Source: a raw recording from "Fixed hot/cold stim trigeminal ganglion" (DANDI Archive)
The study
Larval zebrafish are imaged by two-photon microscopy while flowing water is warmed and cooled in a fixed sequence, to ask how neurons of the trigeminal ganglion (somatosensory neurons of the head) respond to heat and cold. The archive also names the lateral hypothalamus.

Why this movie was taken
It is one of many recordings, several planes per fish, each with its own run; not chosen for what it shows. Fish 59, 6 days old, nac -/-; Elavl3-H2B:GCaMP6s: nuclear calcium indicator in neurons, brighter when calcium rises. The file name says 'vglut', possibly a second label. One panel, single plane (index 4) aimed at the trigeminal ganglion; neighbouring brain and ganglia may be included; nothing is labelled, and orientation may be rotated or mirrored. 0-1073 s, 198 frames, each averaging 5.4 s, so brief events are blurred. 0.434 µm per pixel; smoothed, fixed contrast, no motion or bleaching correction stated; sideways or depth shifts can mimic activity. Approximate water temperature: 24 °C at start, 20.6 at 90 s, 24 at 148 s, 27.5 at 175-205 s, 30 at 228-316 s, 20.8 at 432 s, 19.5 at 509 s, 24 at 561-638 s, 29 at 679-748 s, 24 at 882 s, 19.5 at 983 s, 26 at 1038-1073 s.

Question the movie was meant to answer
Does nuclear calcium signal change with water temperature, in which cells, and when?

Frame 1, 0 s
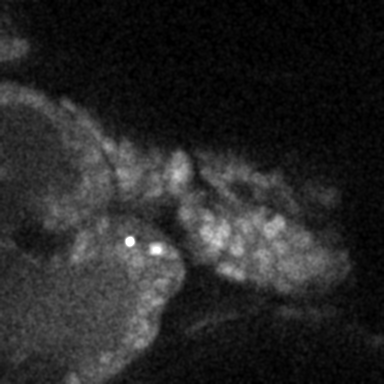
The large packed cluster of neuronal nuclei beside the brain is probably the trigeminal ganglion, separated from it by a dark cell-free gap. The smaller cells nearer the brain and the strip lying over the ganglion could be part of it or a neighbouring ganglion, since the anterior lateral line ganglion lies close beside the trigeminal at this age (PMC10423815). In the brain, cell bodies form a rim around dimmer interiors that are probably neuropil, where a nuclear reporter gives little signal.

Trigeminal neurons send one axon branch to the skin of the head and another into the hindbrain. In larval zebrafish, work elsewhere found that trigeminal neurons expressing the channel TRPV1 are driven increasingly from about 28 °C upward and that TRPV1 drives heat avoidance, whereas TRPA1 mainly reports noxious chemicals (PMC4294643). Firing opens voltage-gated calcium channels, and calcium spreading into the nucleus brightens GCaMP6s with a lag and a slow decay. The temperature sequence, which first cools and then warms the water, will test which cells follow absolute temperature, which follow its change, and which ignore both.

Now, at 24 °C, the ganglion is unevenly bright: a few groups of nuclei stand out among dimmer neighbours. One frame cannot separate ongoing activity from differences in expression or depth. Two intensely bright spots near the brain's edge could be very active neurons, but strong expression, a second label or unhealthy cells are equally possible.

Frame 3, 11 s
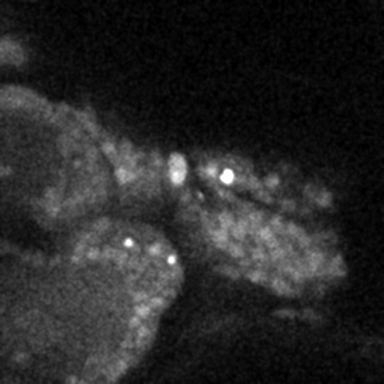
The fish's head has most likely shifted in depth, so the plane now cuts through a different set of neurons, and most of these changes cannot be read as a temperature response. The ganglion's bright nuclear groups fade into a more even texture within 11 s. At the same time the dark gap between its main mass and the overlying strip of cells changes shape, and the oval body at the ganglion's inner end becomes sharper. Calcium alone would not redraw tissue boundaries. In the brain, one very bright spot shrinks, its neighbour dims and a third appears at the margin, as expected of small, strongly fluorescent cells or bodies entering and leaving focus.

One strip neuron near the oval body behaves differently and has probably fired: its nucleus goes from inconspicuous to intense in a single frame by 5 s, stays intense at 11 s, and is then joined more faintly by a neighbour closer to the oval body. Strip nuclei around them brighten far less, so calcium entry explains this pair at least as well as refocusing. Some ganglion dimming could also be calcium decaying after activity at scan onset. The water has barely begun to cool, making a cold response unlikely.

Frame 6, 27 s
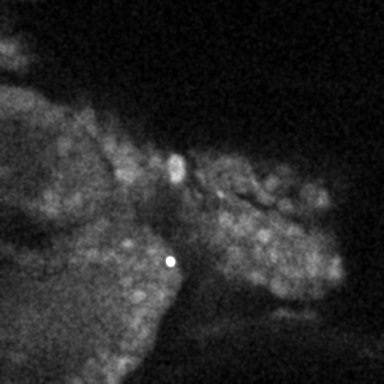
The head most likely continues to move in depth, so the plane is still passing through new layers of neurons, and no cold response can be expected because the water is still at 24 °C. The strip neuron that became intense is falling back: less than half its rise is left at 16 s and it matches its neighbours by 22 s. A stepwise fall over about 10 s is what calcium leaving a nucleus should look like, so a brief firing burst fits better than a cell leaving focus.

In the brain, one bright spot fades stepwise while its neighbour at the margin grows and then holds, as expected of compact bodies at different depths. Tissue borders change too: the cleft between strip and ganglion sharpens, and the dark space between the two brain lobes partly fills with cells. A few ganglion nuclei, including one near the centre, become more distinct by 22-27 s, most simply because they are coming into focus.

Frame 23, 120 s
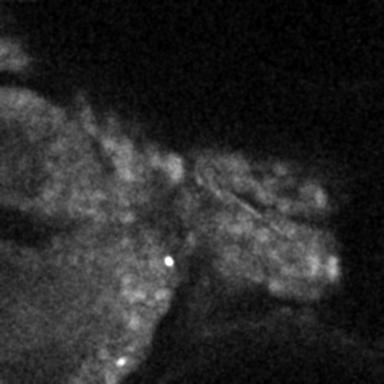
One neuron at the ganglion's brain-facing lower edge probably fires near the coldest point of the first cooling, making it the first ganglion candidate for a cold response. Its nucleus is inconspicuous at 76 s, starts to rise at 82 s, is bright at 87 s, when the water is about 21 °C, and is back among its neighbours by 103 s. A nucleus in the brain, beside the cleft between the two lobes, brightens at almost the same time, from 76 to 87 s, and is dim again by 93 s. The head drifts slightly in depth during this time, as a brain spot brightens and dims again around 93 s, but the nuclei around both cells keep their pattern, so calcium entry fits better than refocusing. Most of the ganglion shows no matching rise, arguing against a uniform temperature effect on GCaMP6s. A cell at the strip's outer end also looks brighter at 76-87 s, but it climbed gradually. One event cannot separate cold sensing from spontaneous firing.

As the water rewarms the head shifts further in depth by 120 s: the brain margin is redrawn, the bright cell between brain and ganglion dims and changes outline, and a thin line, perhaps a sheath or fibre, appears along the cleft. The ganglion's two outermost nuclei and a spot at the brain's lower margin brighten in step with this, so neither can be assigned to rewarming.

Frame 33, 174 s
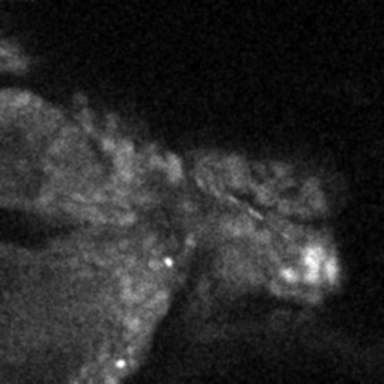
A group of neurons at the ganglion's outer end has begun firing as the water warms past its starting temperature, the strongest candidate so far for a heat response. One nucleus in the group flashes alone at 158 s, at about 25 °C; then at 169 s, at about 26.7 °C, several adjacent nuclei brighten strongly within one frame and stay bright at 174 s, including a separate nucleus on the group's inner, lower side, while most of the ganglion stays dim. Heat-activated TRP channels in their skin endings could drive this.

The same region stayed nearly steady at about 24 °C from 120 to 148 s, so either a higher temperature or the faster rise afterward may matter. The single flash halves within 5 s while the tissue around it keeps its focus, so it is probably a short burst of calcium rather than refocusing.

A neuron at the strip's inner end, beside the oval body, also becomes intense for one frame at 153 s, before the group starts, with a neighbour weakly joining. The same two cells brightened at 11 s in water of almost the same temperature, so spontaneous firing is likelier than heat sensing; strong spontaneous calcium transients are reported in trigeminal neurons (PMC10423815).

A small depth shift accompanies the final frames: the bright spot at the brain's margin shrinks and a cell appears beside it. It may add to the change, although the ganglion's outline and cleft largely persist.

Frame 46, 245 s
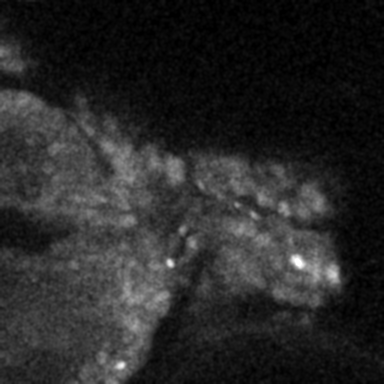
The neurons at the ganglion's outer end fire in repeated short bursts as the water heats. Their strongest burst so far peaks at 180 s, just as the water reaches 27.5 °C; it is fading at 185 s and over by 191 s although the water holds near that temperature. They rise again from 207 s as warming resumes, peak at 218 s at about 29 °C, flicker at 229 s, and flash once more at 240 s, after the water has settled at 30 °C. Ganglion borders change little through these cycles, so they strengthen the case for a heat response over refocusing. Fading at a steady temperature suggests adaptation, perhaps from TRP channels desensitising or sodium channels inactivating, but the flash in steady heat shows that rising temperature is not essential.

One cell at the strip's outer end joins only the second rise, brightest from 212 to 223 s and dimming by 234 s. A cell in that area looked brighter during cooling, so its selectivity is uncertain.

At 234 s a nucleus on the group's inner side becomes intense and stays so at 245 s while the rest of the group flickers. It may need about 30 °C to fire. The brain-margin spot dims and cells appear beside the gap as the head drifts, but that drift is gradual and this nucleus jumps within one frame, so sustained firing is the better explanation.

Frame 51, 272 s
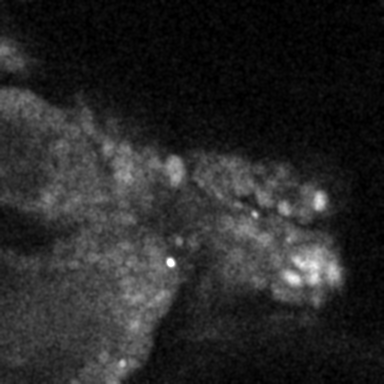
Several neurons at the ganglion's outer end fire together again although the water has held near 30 °C for about 40 s. The group is mostly subdued from 245 to 267 s, then several adjacent nuclei brighten within one frame at 272 s, including the separate inner, lower nucleus that also took part in the earlier bursts. Sustained heat could drive repeated bursts. A small movement of the fish could excite touch-sensitive neurons too, but the tissue does not jump in this frame.

Timing differs between cells. The inner nucleus that lit up at 234 s stays intense until 267 s and is only slightly dimmer at 272 s, consistent with prolonged firing lasting more than half a minute. The cell at the strip's outer end brightens gradually from 256 s, suggesting a slower response.

Depth drift continues slowly: cells beside the gap fade and the brain-margin spot grows, mostly before 267 s. The ganglion's preserved outline at 272 s makes refocusing an unlikely cause of the group's sudden brightening.

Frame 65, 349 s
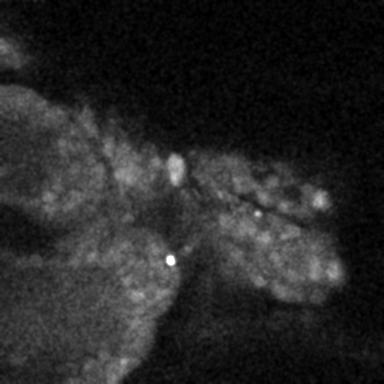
The outer-end neurons keep bursting on and off through the rest of the hot hold. The burst at 272 s is over by 278 s, a weaker one follows at 300 s, and at 316 s, as the 30 °C hold ends, the same adjacent nuclei flare together almost as strongly as in the early bursts, including the separate inner, lower nucleus; by 321 s they are dim again. The plane hardly moves across this flare, so on and off within 5 s each way reflects calcium rather than focus. Sustained heat therefore drives intermittent bursts rather than steady firing, perhaps as channels desensitise and recover. The water is falling from 29.8 °C after 316 s and no further burst appears.

The intense inner nucleus is still bright at 278 s and fades to its neighbours' level by about 289 s, a decay that suits calcium leaving the nucleus after firing stops; it does not join the flare. A single neuron in the lower ganglion, away from the group, also flashes at 294-300 s.

The two outermost nuclei remain moderately bright from 300 s into early cooling, dimming only slightly. This could be weaker, tonic firing or simply higher baseline fluorescence. The cell at the strip's outer end is still intense at 283 s, fades by 310 s before cooling starts, and partly recovers by 338 s.

No clear cold response appears by 349 s, but the water is still near 28 °C.

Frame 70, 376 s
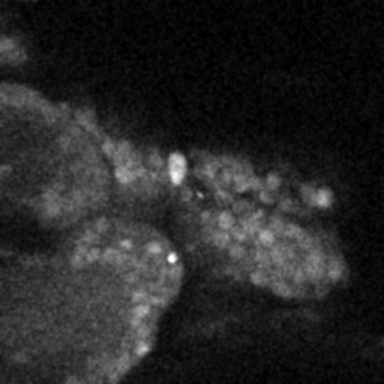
Two neighbouring neurons at the strip's inner end, next to the bright oval body, fire briefly as the water cools through about 27 °C. Both nuclei stand out at 359 s and one becomes intense at 365 s, when the cell at the strip's outer end also brightens. The same pair flashed at 5-11 s in water near 24 °C, and one of them did so strongly at 153 s while the water was starting to warm. Firing at steady, rising and falling temperature argues against a thermal cue; spontaneous activity or an unmeasured stimulus fits better. Most of the brightness is gone by 370 s and the rest by about 387 s. A change of focus would have to strike the same two cells three times at different depths, so calcium is the better reading.

A slower depth drift runs underneath: the cleft between strip and ganglion fills in, its small bright body fades, and distinct cells emerge along the brain's lower lobe. The ganglion's two outermost nuclei also dim gradually, in step with that drift, so the end of a weak heat-driven discharge need not be invoked. Most of the ganglion shows no sharp cooling response.

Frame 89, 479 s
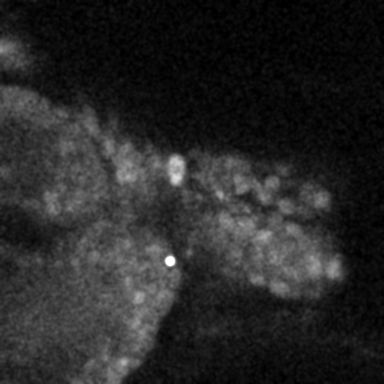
Most of the ganglion stays quiet as the water cools from about 26 to 20 °C, so neither falling temperature nor cold evokes a clear population response. The earlier cold candidate at the brain-facing lower edge shows no distinct flash on passing 21 °C, although the plane lies close to the depth at which it flashed before. A brief event could be missed, but this weakens its case as a reliable cold sensor; the brain cell that lit up with it also stays dim so far. The cell at the strip's outer end dims early and stays subdued, arguing against sustained cold activation there. In the brain's lower lobe, single nuclei near its margin stand out briefly around 376-381 s and 425 s, which may be unrelated spontaneous firing.

Most later change is probably depth drift, which speeds up after about 447 s, once the cooling has slowed: the brain-margin spot swells, its two dimmer neighbours fade, and the dark space between the brain lobes fills in. In the same period the ganglion's two outermost nuclei become more distinct near 20 °C. Cold firing is possible, but refocusing is likelier. Their brightness in both warm and cold water weakens my suggestion of a tonic heat-driven discharge, and favours high baseline fluorescence seen at varying depth.

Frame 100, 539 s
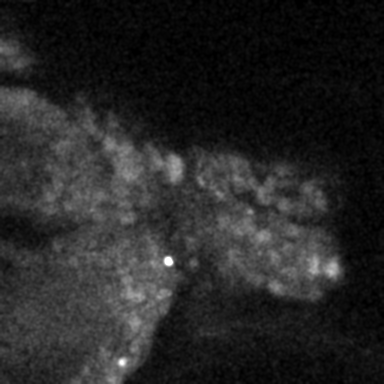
Through the coldest stretch, near 19.5 °C, the ganglion still shows no distinct cold response: its nuclei change little from 479 to 517 s, which further weakens the case for a sizeable cold-activated population in this plane. In the brain, the nucleus beside the cleft between the lobes brightens faintly for one frame at 496 s. It did the same, more strongly, near 21 °C in the first cooling, so cold may drive this central neuron, although the signal is small.

As the water rewarms, the two outermost ganglion nuclei become somewhat clearer by 528 s and bright at 539 s, at roughly 22 °C. They also brightened in the first rewarming, between 103 and 125 s, again while tissue borders were being redrawn. A depth shift is the likelier cause both times, because between 528 and 539 s the oval body dims, small bright bodies in the cleft fade, the spot at the brain margin shrinks and faint cells appear in the gap.

A compact spot at the brain's lower margin also becomes intense at 539 s. A bright spot appeared there during the first rewarming too. Temperature-sensitive firing is possible, but warming probably shifts the head or its mounting, making refocusing follow the stimulus.

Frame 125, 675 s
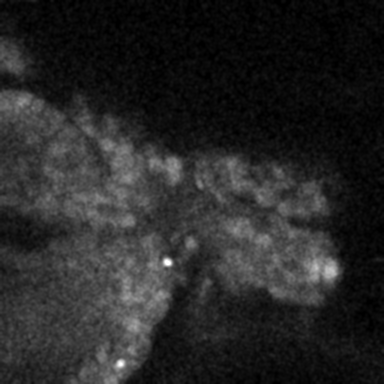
Neurons at the ganglion's outer end probably respond to heating again. They change little while the water holds at 24 °C, then several adjacent nuclei on the inner side of the two outermost ones brighten together at 654 s, at about 26.5 °C. This is close to the temperature at which the group first brightened together during the earlier heating, and the repeat makes chance firing less likely. The burst is weaker than the earlier ones and has faded by 664 s although the water is still warming, which suits a brief discharge. The ganglion's outline and cleft largely persist; a small depth shift, shown by the clearer cell in the gap and the altered oval body, may exaggerate the fall.

The cell at the strip's outer end brightens slightly by 610 s, peaks at 632-637 s and fades by 670 s. It therefore rises at steady 24 °C and falls during heating, so heat alone does not explain it.

The two outermost nuclei and the spot at the brain's lower margin stay bright through the 24 °C hold, which weakens my suggestion that warming drove them at 539 s.

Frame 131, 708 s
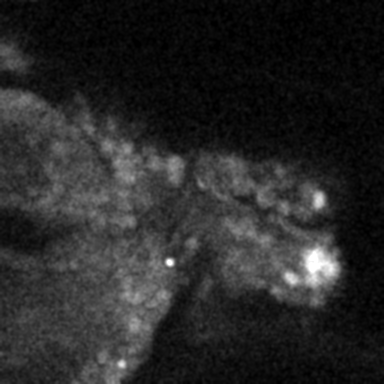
Neurons at the ganglion's outer end are firing strongly in sustained heat, in their largest burst since the first heating. With the water near 29 °C, several adjacent nuclei brighten at 686 s, stay raised, then surge at 708 s, about 30 s into the hold. A separate nucleus on the group's inner, lower side brightens at 686 s, dims, then climbs from 703 s to become intense. Most of the ganglion stays dim, so heat recruits a local subset. During the earlier 30 °C hold the same cells also burst at intervals well after warming had stopped. Slow warming of the skin or an intermittent firing pattern could explain this, and a simple adapting response to rising temperature cannot.

The cell at the strip's outer end brightens gradually from 697 s. Because it also rose slowly during the first hot hold, I was too quick to discount heat sensing there, although it is not exclusive to heat.

The cleft and brain texture change slightly by 708 s, so a small depth shift or movement-evoked touch may contribute, but the brain-margin spot is nearly steady and the rise began earlier.

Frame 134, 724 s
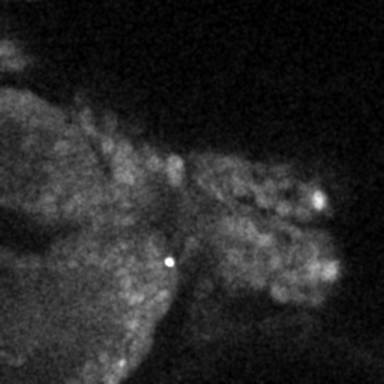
The outer-end neurons stop their strong burst although the water is still near 29 °C, so continued heat again fails to keep them firing. About two thirds of the surge is gone by 714 s, a quarter remains at 719 s, and by 724 s only the outermost nuclei stand out. The bursts in the first hot hold also ended by themselves, making self-terminating discharge a recurring pattern here. Channel desensitisation or inactivation could end it, but so could the end of a movement or touch, since the surge was sudden and came well after heating.

The separate inner, lower nucleus falls with the group. A fading tail over 10-15 s is what nuclear calcium clearance should give, so refocusing is not needed to explain it, although the spot at the brain's lower margin and the cell in the gap fade as the head drifts slightly.

The strip's outer cell stays intense throughout, so its calcium outlasts the group's. A slower, sustained heat response fits, as in the first hold, but its earlier rise at 24 °C still argues against heat alone.

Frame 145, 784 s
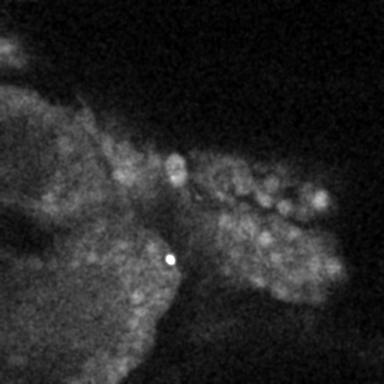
The heat-evoked bursts at the ganglion's outer end are over, and none recurs in the rest of the hot hold or at the switch to cooling. What remains are the two outermost nuclei, which hold a nearly constant moderate brightness from 724 to 768 s and dim only afterward. A constant glow fits their high baseline fluorescence better than continued firing, and their late dimming comes with a depth shift.

The strip's outer cell drops a step at 735 s, as the water dips to about 28 °C, recovers to near its former level by 768 s after the water returns to 29 °C, and dims steadily from 773 s as cooling sets in. Its calcium may be following temperature, although drift could contribute to the last part. A neuron at the strip's inner end, one of the pair that flashed earlier, gives a weak flash at 757 s in hot water, again at no consistent temperature.

Between 773 and 784 s the oval body sharpens, a small body appears in the cleft, the cell in the gap disappears and the spot at the brain's lower margin fades. Several central ganglion nuclei become distinct in the same step, so refocusing is likelier than a cooling response, though weak activation cannot be excluded.

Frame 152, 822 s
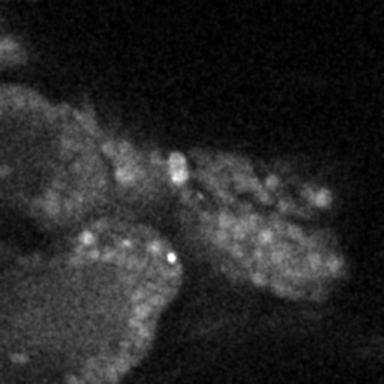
The ganglion shows no clear response as the water cools from roughly 28 to 25 °C. The outer-end neurons stay quiet and the strip's outer cell dims further, so the heat-evoked activity has largely ended. The two neurons at the strip's inner end do not repeat the brief flash they gave near 27 °C in the previous cooling, in line with firing that ignores temperature.

The main change is in the brain's lower lobe. Two nuclei near its margin gradually become clearer by 812 s, while the lobe's cellular rim separates more sharply from the dim, probable neuropil, the bright margin spot shrinks and strip nuclei along the cleft fade: the head is moving in depth. Cells also emerged along this lobe during the earlier cooling, so temperature may itself shift the head or mounting, as I suspected during rewarming.

A third nucleus, farther inside, behaves differently. It more than doubles in one frame at 822 s, while the drift continues only gradually, so this central neuron has more likely fired than come into focus.

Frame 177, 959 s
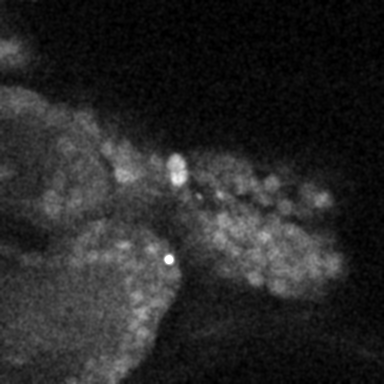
The ganglion again shows no clear population response as the water cools from about 25 to 20 °C. Its nuclei largely keep their pattern while the outer-end neurons stay without a burst and the strip's outer cell remains subdued. The early cold candidate's region shows no distinct flash near 21 °C, so that response has now failed to repeat in two coolings. One other ganglion nucleus, nearer the centre, rises modestly for a frame at 942 s, at about 20 °C.

The brain nucleus beside the cleft between the lobes brightens again, faintly, at the same moment. It has now done so in all three coolings, each time at 21 °C or below and never in warm water, which makes it the best candidate for a cold-driven neuron here, though a weak one.

The brain cell that lit up at 822 s stays bright at 828 s and fades by 839 s while the plane hardly moves, as a calcium transient should.

Slow depth drift probably explains most other changes. The brain-margin spot enlarges between 844 and 893 s as two neighbouring nuclei fade, then partly recover by 937 s, and a second small body emerges in the cleft. The spot also swelled, and dimmer neighbours faded, late in the previous cooling, which supports temperature-linked movement of the head or mounting.

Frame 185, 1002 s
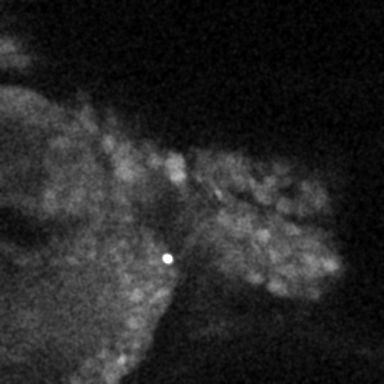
The ganglion shows no distinct cold response as the water bottoms out near 19.5 °C, and no burst as it rewarms to roughly 22 °C. The early cold candidate at the brain-facing edge stays unremarkable, so that single flash remains unrepeated. In the brain, the nucleus beside the cleft between the lobes brightens once more at 975-980 s, at the coldest point, and is dim again as rewarming starts. This strengthens the case that cold drives it. The strip's outer cell dims during early rewarming, which gives no support for cold activation there, because a depth shift accompanies it.

One outermost ganglion nucleus is somewhat clearer by 1002 s. The outermost nuclei also sharpened near 22 °C in the previous rewarming, so weak activation by warming is possible. Again, though, the oval body dims and a small body in the cleft fades, while the space between the brain lobes fills in and a faint band, perhaps nerve fibres, appears between brain and ganglion. This repeat favours temperature-linked depth movement over calcium. Nuclei in the brain's lower lobe already blur by 975-980 s, before rewarming but after the cooling has nearly stopped, as if the head follows recent changes in temperature and relaxes once they slow.

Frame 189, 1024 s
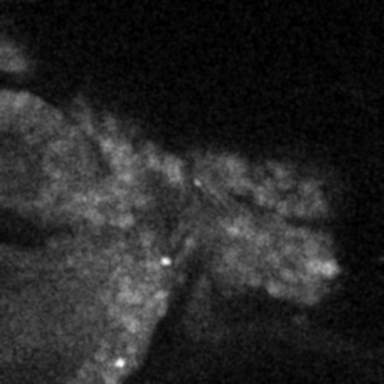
The fish's head is probably moving in depth again as the water rewarms from about 22 to 25.7 °C, which limits what can be said about firing. From 1008 s the brain-margin spot shrinks steadily, a cell and thin fibre-like band emerge in the gap between brain and ganglion, and the oval body dims. One distinct central ganglion nucleus also fades into its neighbours. The compact spot at the brain's lower margin brightens gradually, as it has in all three rewarmings. That repeat fits temperature-linked displacement of the head or mounting better than calcium.

The outermost ganglion nuclei also brighten, gradually from 1013 s, with an adjacent inner neighbour clearer by 1024 s. Early heat-evoked firing is possible, but the water is still slightly below the roughly 26.5 °C at which this group twice burst together. The same nuclei brightened during the previous rewarmings alongside similar tissue changes, so refocusing is likelier. Most of the ganglion shows no burst.

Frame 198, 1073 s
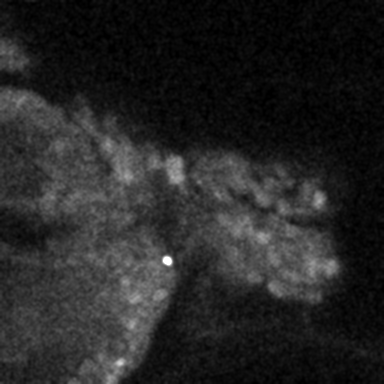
The fish's head most likely moves back in depth as the water slips from 26 to about 25 °C, undoing much of the preceding shift. Little changes until 1046 s. Then, by 1068 s, the brain-margin spot swells, the oval body sharpens, and the gap cell, its fibre-like band and the lower-margin spot fade. The reversal follows a small dip that bottoms near 1063 s, and it fits a head or mounting that responds to recent temperature change and relaxes within about a minute.

The outermost ganglion nuclei stay bright through 1046 s and dim during the return, favouring refocusing over early heat firing at 1024 s. The group gives no burst at about 26 °C, just short of where it burst together before, so a slightly higher temperature may be needed.

The strip's outer cell brightens by 1068-1073 s as the water rewarms to 26.4 °C. A slow heat response is possible, but its earlier rise at 24 °C and this shift leave it unresolved. The outer-end group's repeated bursts in hotter water remain the best evidence for heat sensing. For cold, no ganglion response in this plane proved repeatable; only one faint brain nucleus brightened in every cooling.

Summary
Trigeminal neurons carry touch and temperature signals from the skin of the head to the hindbrain. When they fire, calcium enters and spreads to the nucleus, where GCaMP6s reports it with a lag and slow decay.

In this plane, a small group at the ganglion's outer end fired in short, repeated bursts in warm water: at 169-185 s (peaking at 180 s, 27.5 °C), 218-240 s (29-30 °C), 272, 300 and 316 s (30 °C hold), 654 s (26.5 °C) and 686-708 s (29 °C). One inner member stayed bright from 234 to 278 s. Each burst ended while the water was still warm, so these neurons probably fire intermittently, with or without adaptation. Most of the ganglion stayed dim. One cell at the overlying strip's outer end rose slowly in both hot holds but also brightened at 24 °C. Two neurons at the strip's inner end flashed at 5-11, 153 and 365 s at unrelated temperatures, so they were probably spontaneously active. Cooling evoked no repeatable ganglion response, but one brain nucleus beside the cleft between the lobes brightened faintly in every cooling.

The head also shifted in depth, abruptly at the start and then after every temperature change. Gradual changes in the two outermost ganglion nuclei, the oval body and the bright brain spots follow that movement and are mainly refocusing.

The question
Yes for heat in a few cells, weakly for cold. All 11 distinct brightenings of the outer-end group came at 25-30 °C, although the water was above 25 °C for under half the run, and the ganglion's outline persisted through them. Two neighbouring planes of the same fish, recorded in separate runs, show bursts at the same place, nearly all in warm water, at times that differ between runs. The group first burst together at about 26.5 °C in both main heatings and did not do so here at 26 °C near the end, but the neighbouring planes did burst at 25-26 °C then, so no sharp threshold can be set. For cold, the brain nucleus rose at 76-87, 496, 942 and 975-980 s, always at 21.5 °C or below, and the same site brightened in cold water in the plane on one side. One ganglion neuron flashed near 21 °C at 87 s without a clear repeat. Small signals, depth drift and few repeats limit this, and absence here does not exclude cold cells in other planes.

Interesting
1. The heat-responsive neurons lie together at one end of the ganglion and burst on and off in steady heat. Shared skin territory, birth date or TRP channel expression could group them. TRPV1 neurons elsewhere are reported active from about 28 °C (PMC4294643), slightly above the first bursts here. Flow on the skin is a weaker explanation, since water jets did not drive trigeminal neurons in another study (PMC10423815). Fairly sure of the clustering, which three planes share; its cause is a guess. TRPV1 labelling, tracing of skin branches and tail tracking would test it.

2. The cold-linked brain nucleus could be a central neuron receiving cold signals, even though no repeatable cold cell was found in the ganglion plane. Low to moderate confidence, because the signal is small. Brain volumes imaged through repeated cold steps would decide.

3. Head depth follows recent temperature change rather than temperature itself, relaxing within about a minute (correlation 0.95 with temperature relative to its preceding minute, and over 0.8 in both neighbouring planes). Thermal expansion of the mounting or chamber is a likely cause. Because displacement is locked to the stimulus, a cell that only moves through focus can look temperature-tuned, as the spot at the brain's lower margin does. High confidence in the link, low in its mechanism. A calcium-independent reference label with depth correction would remove it.

